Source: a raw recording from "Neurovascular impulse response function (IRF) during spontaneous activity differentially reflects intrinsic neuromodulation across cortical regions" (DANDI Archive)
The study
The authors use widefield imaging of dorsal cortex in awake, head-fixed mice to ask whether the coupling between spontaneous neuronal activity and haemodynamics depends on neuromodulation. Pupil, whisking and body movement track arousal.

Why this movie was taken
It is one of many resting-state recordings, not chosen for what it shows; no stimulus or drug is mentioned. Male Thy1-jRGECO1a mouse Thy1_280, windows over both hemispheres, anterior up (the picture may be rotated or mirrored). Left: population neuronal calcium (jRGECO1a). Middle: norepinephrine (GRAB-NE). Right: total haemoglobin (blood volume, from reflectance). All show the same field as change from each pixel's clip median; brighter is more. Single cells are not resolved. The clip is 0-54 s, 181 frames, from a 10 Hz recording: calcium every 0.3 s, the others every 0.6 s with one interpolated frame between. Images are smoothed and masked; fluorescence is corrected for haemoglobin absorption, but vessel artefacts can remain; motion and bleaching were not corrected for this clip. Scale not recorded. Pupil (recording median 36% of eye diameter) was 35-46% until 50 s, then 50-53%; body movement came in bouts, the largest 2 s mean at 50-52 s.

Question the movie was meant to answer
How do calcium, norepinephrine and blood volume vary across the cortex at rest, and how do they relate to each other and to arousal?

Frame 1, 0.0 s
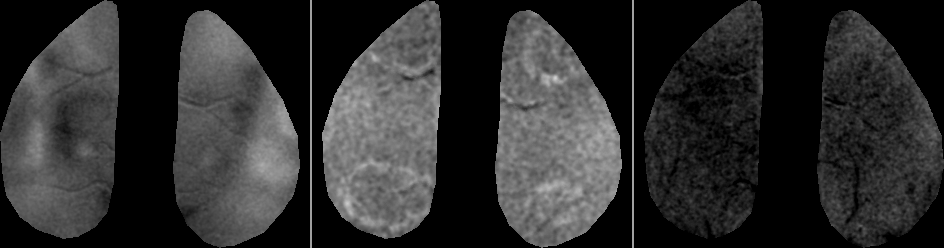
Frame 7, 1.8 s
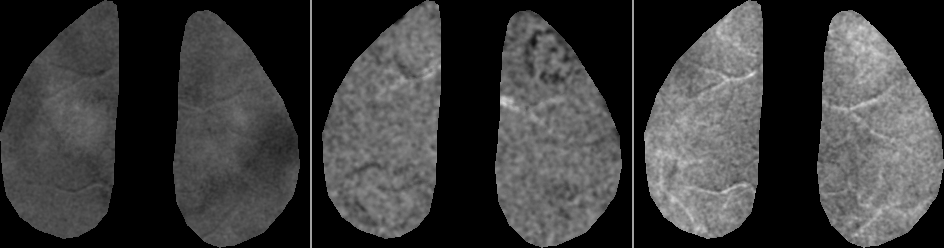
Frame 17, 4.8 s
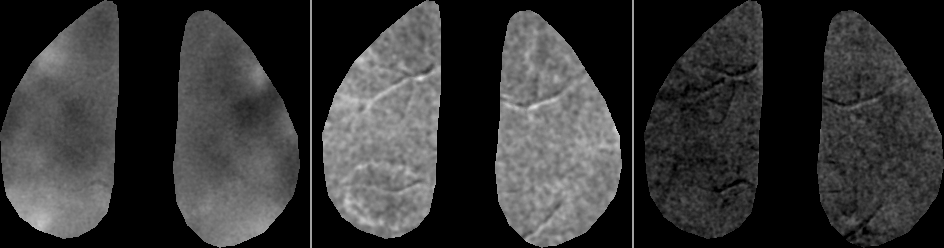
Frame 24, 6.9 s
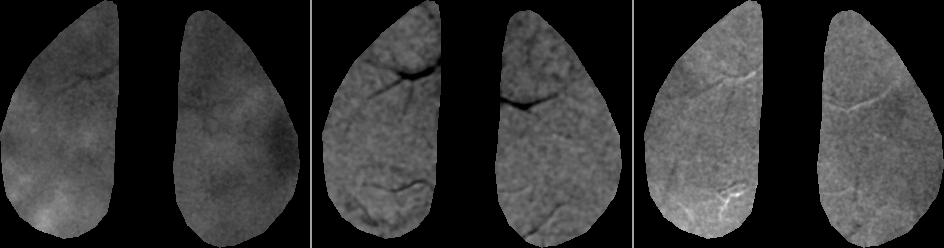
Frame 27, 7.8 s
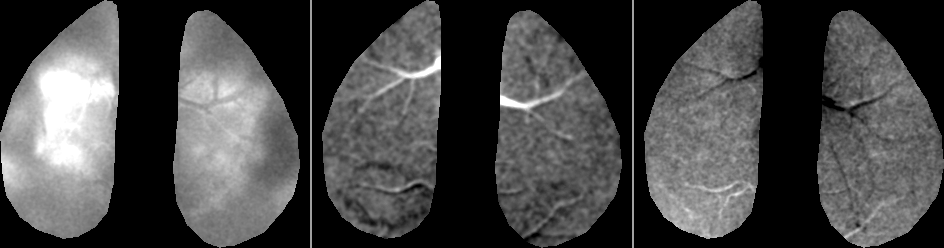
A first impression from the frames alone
Rim contrast separates sustained norepinephrine-signal changes from brief swings and does not simply follow blood. Frames: rims are bright at 0.0, 4.8, 36.3-36.9 and 49.2-54.0 s, and dark at 6.9-8.4, 16.8-18.3 and 33.9 s. They are weak or absent in the large brief signal rise at 22.2 s and the dip at 41.4 s. They are also inconspicuous at 20.4 and 29.7 s although blood is low, and at 10.5 s although blood is high. The notes treated the rims as blood-absorption residue, which predicts bright rims whenever blood is low. Inference: they appear mainly when the norepinephrine and blood signals oppose each other. The roughly paired sites could mark edges of sensor expression, perhaps injection sites, with a different sensor-to-background ratio. Rim contrast might then help sort real release from artefact.

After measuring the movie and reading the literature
Norepinephrine-image rings look like a brightness-threshold artefact
Thin rings in the norepinephrine images of three mice behave like lines of equal brightness at which the recording over-amplifies any change in light, so they follow norepinephrine and blood together and are poor evidence of how norepinephrine is released; the raw images that would prove this were not available.

First, what could not be done: the deciding test, plotting rims over mean raw 470-nm counts, needs images that were not available. The cause below is inferred.

The norepinephrine panel shows thin contours around four sites, two per hemisphere. They are real features of the processed data: three measurable sites brighten and darken together (r about 0.9), about six times more than sham rings. The reader was right that blood alone does not set them. HbT explains 58% of rim contrast, GRAB 52%, both 90%. Rims show best when the two oppose, because contrast follows GRAB minus about 1.4 times HbT, roughly the uncorrected fluorescence (r=0.92-0.95). The title claim is not supported. Rims are present in the brief rise at 22.2 s, and a slow/fast split adds almost nothing; slow GRAB weighs more only when the last seconds are included.

Rims occur in 5 of 5 active-sensor movies from three mice and not in the single mutant-sensor movie. That absence fits a real sensor response as well as a dimmer sample, so it decides nothing. In the other session of the same mouse, vessels align but rims lie elsewhere, by 10-18 pixels at some angles of one site, so fixed anatomy is unlikely.

Fluorescence should fall off smoothly around a bright spot, so a closed contour is what a line of equal brightness looks like. If recording is non-linear at one level, changes are exaggerated along that line. Bright rims should then sit outside dark rims. They do, by 0.8-1.5 pixels at three of three sites, although a linear two-signal fit gives about half of this. The stronger test is curvature: upward outside the rim, downward inside. It has this sign at 10 of 10 sites in five movies and exceeds all shifted nulls at 8 of 10, also with linear GRAB and HbT terms included and for three values of k; sham rings average zero, though in one movie the largest sham equals the rim. A simulated fixed-gain rim shows neither effect; a simulated 6% step gives similar rim coefficients but half the displacement.

The hardware is a further inference. The group's published microscope uses Zyla or Sona cameras at 16-bit depth, and joining two gains imperfectly is a plausible source.

Lateral motion, calcium crosstalk and clipping are unlikely; focus was not tested. A real expression or tissue boundary remains possible. The source paper was not found in PMC. The practical message is a caution: check GRAB dF/F near such contours against raw counts before regional comparisons.

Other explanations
Fixed expression rim with a higher sensor-to-background ratio (first reader), ~15%. For: rims around probable injection sites, higher GRAB gain. Against: linear gain gives no curvature, while curvature is seen beyond the null at 8 of 10 sites with linear GRAB and HbT terms included; rims move between sessions. The two weak sites do not exclude it there, and it may coexist with the artefact.
Haemoglobin-correction residue alone, ~3%. For: HbT coefficient -0.43 to -0.52 %/uM at zero lag. Against: GRAB raises R2 from 0.58 to 0.90. A residue is part of the preferred account but does not by itself create a contour.
Real norepinephrine, glial or vascular activity at a lesion edge, ~5%. For: rims move between sessions, as a spreading tissue edge might. Against: 90% of rim contrast is a fixed mix of two global signals; in/out curvature.
Motion or focus, ~2%. Against: same sign on opposite sides; body movement adds ~0; vessel-edge proxies for shift and scale correlate with the raw signal at only 0.03, -0.16 and -0.02. Focus was not directly tested.
Mutant movie: no rims is what a real sensor response would also predict, so it does not help the artefact account. It does not decide either, because expression, exposure, mouse and strain differ.

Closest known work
Nearest opened: PMC11177117 (keyword passages), the same group's dual-fluorescence/reflectance widefield system with Zyla 4.2P or Sona 4.2B-6 at 16-bit depth. Same kind of data; differs in using GRAB-ACh with neonatal sinus injection, and the passages read describe no rims.
PMC9188588 (opened, passages): CMOS calibration; states its approach does not correct possible camera non-linearities. Same broad concern, no isophote rings in dF/F.
PMC12119086 (opened, passages): haemodynamic occlusion is spatially heterogeneous and can explain much of GRAB responses. Same warning, different mechanism; no rings in the passages read.
PMC12526854 (opening only): signal-to-noise drops at the gain switching point in multi-gain sensors; engineering context.
LEFT AS NEW: only a data-quality note, that rims in GRAB dF/F follow uncorrected fluorescence and show level-crossing curvature. No paper describing this was found in the searches made.

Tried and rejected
A filled-core contrast failed (empty core mask, NaN) and was replaced by a 5-14 px surround. Rim masks transferred from the main movie to the other session of the same mouse predicted nothing (r 0.03, -0.44, 0.40), because the rims had moved; so coefficients were not validated out of sample across sessions. Lagged models: GRAB and HbT relations peak at zero lag. Calcium rim: none. Displacement alone is not decisive, since a linear two-factor model gives about half of it; curvature was therefore tested with circular-shift nulls and repeated with linear GRAB and HbT terms, three k values and sham rings. Two of 10 sites failed the null both times. Session dates of the second Thy1_280 movie are not in the record, so the direction of rim movement is unknown. Saturated cores were judged unlikely from the gain maps, not tested on raw counts.
Could processing have made it? The clip's median subtraction, linear display scaling, smoothing (0.8-1.5 px) and interpolation cannot by themselves produce contours confined to the GRAB panel, though median subtraction sets which frames look bright or dark, and smoothing sets the apparent width. The authors' dF/F and haemoglobin correction do produce part of the signal under the preferred account. Rims appear in all 5 active-sensor excerpts, so they are not peculiar to this one. Rim sites for the curvature test were picked by eye from slope maps of the same data.

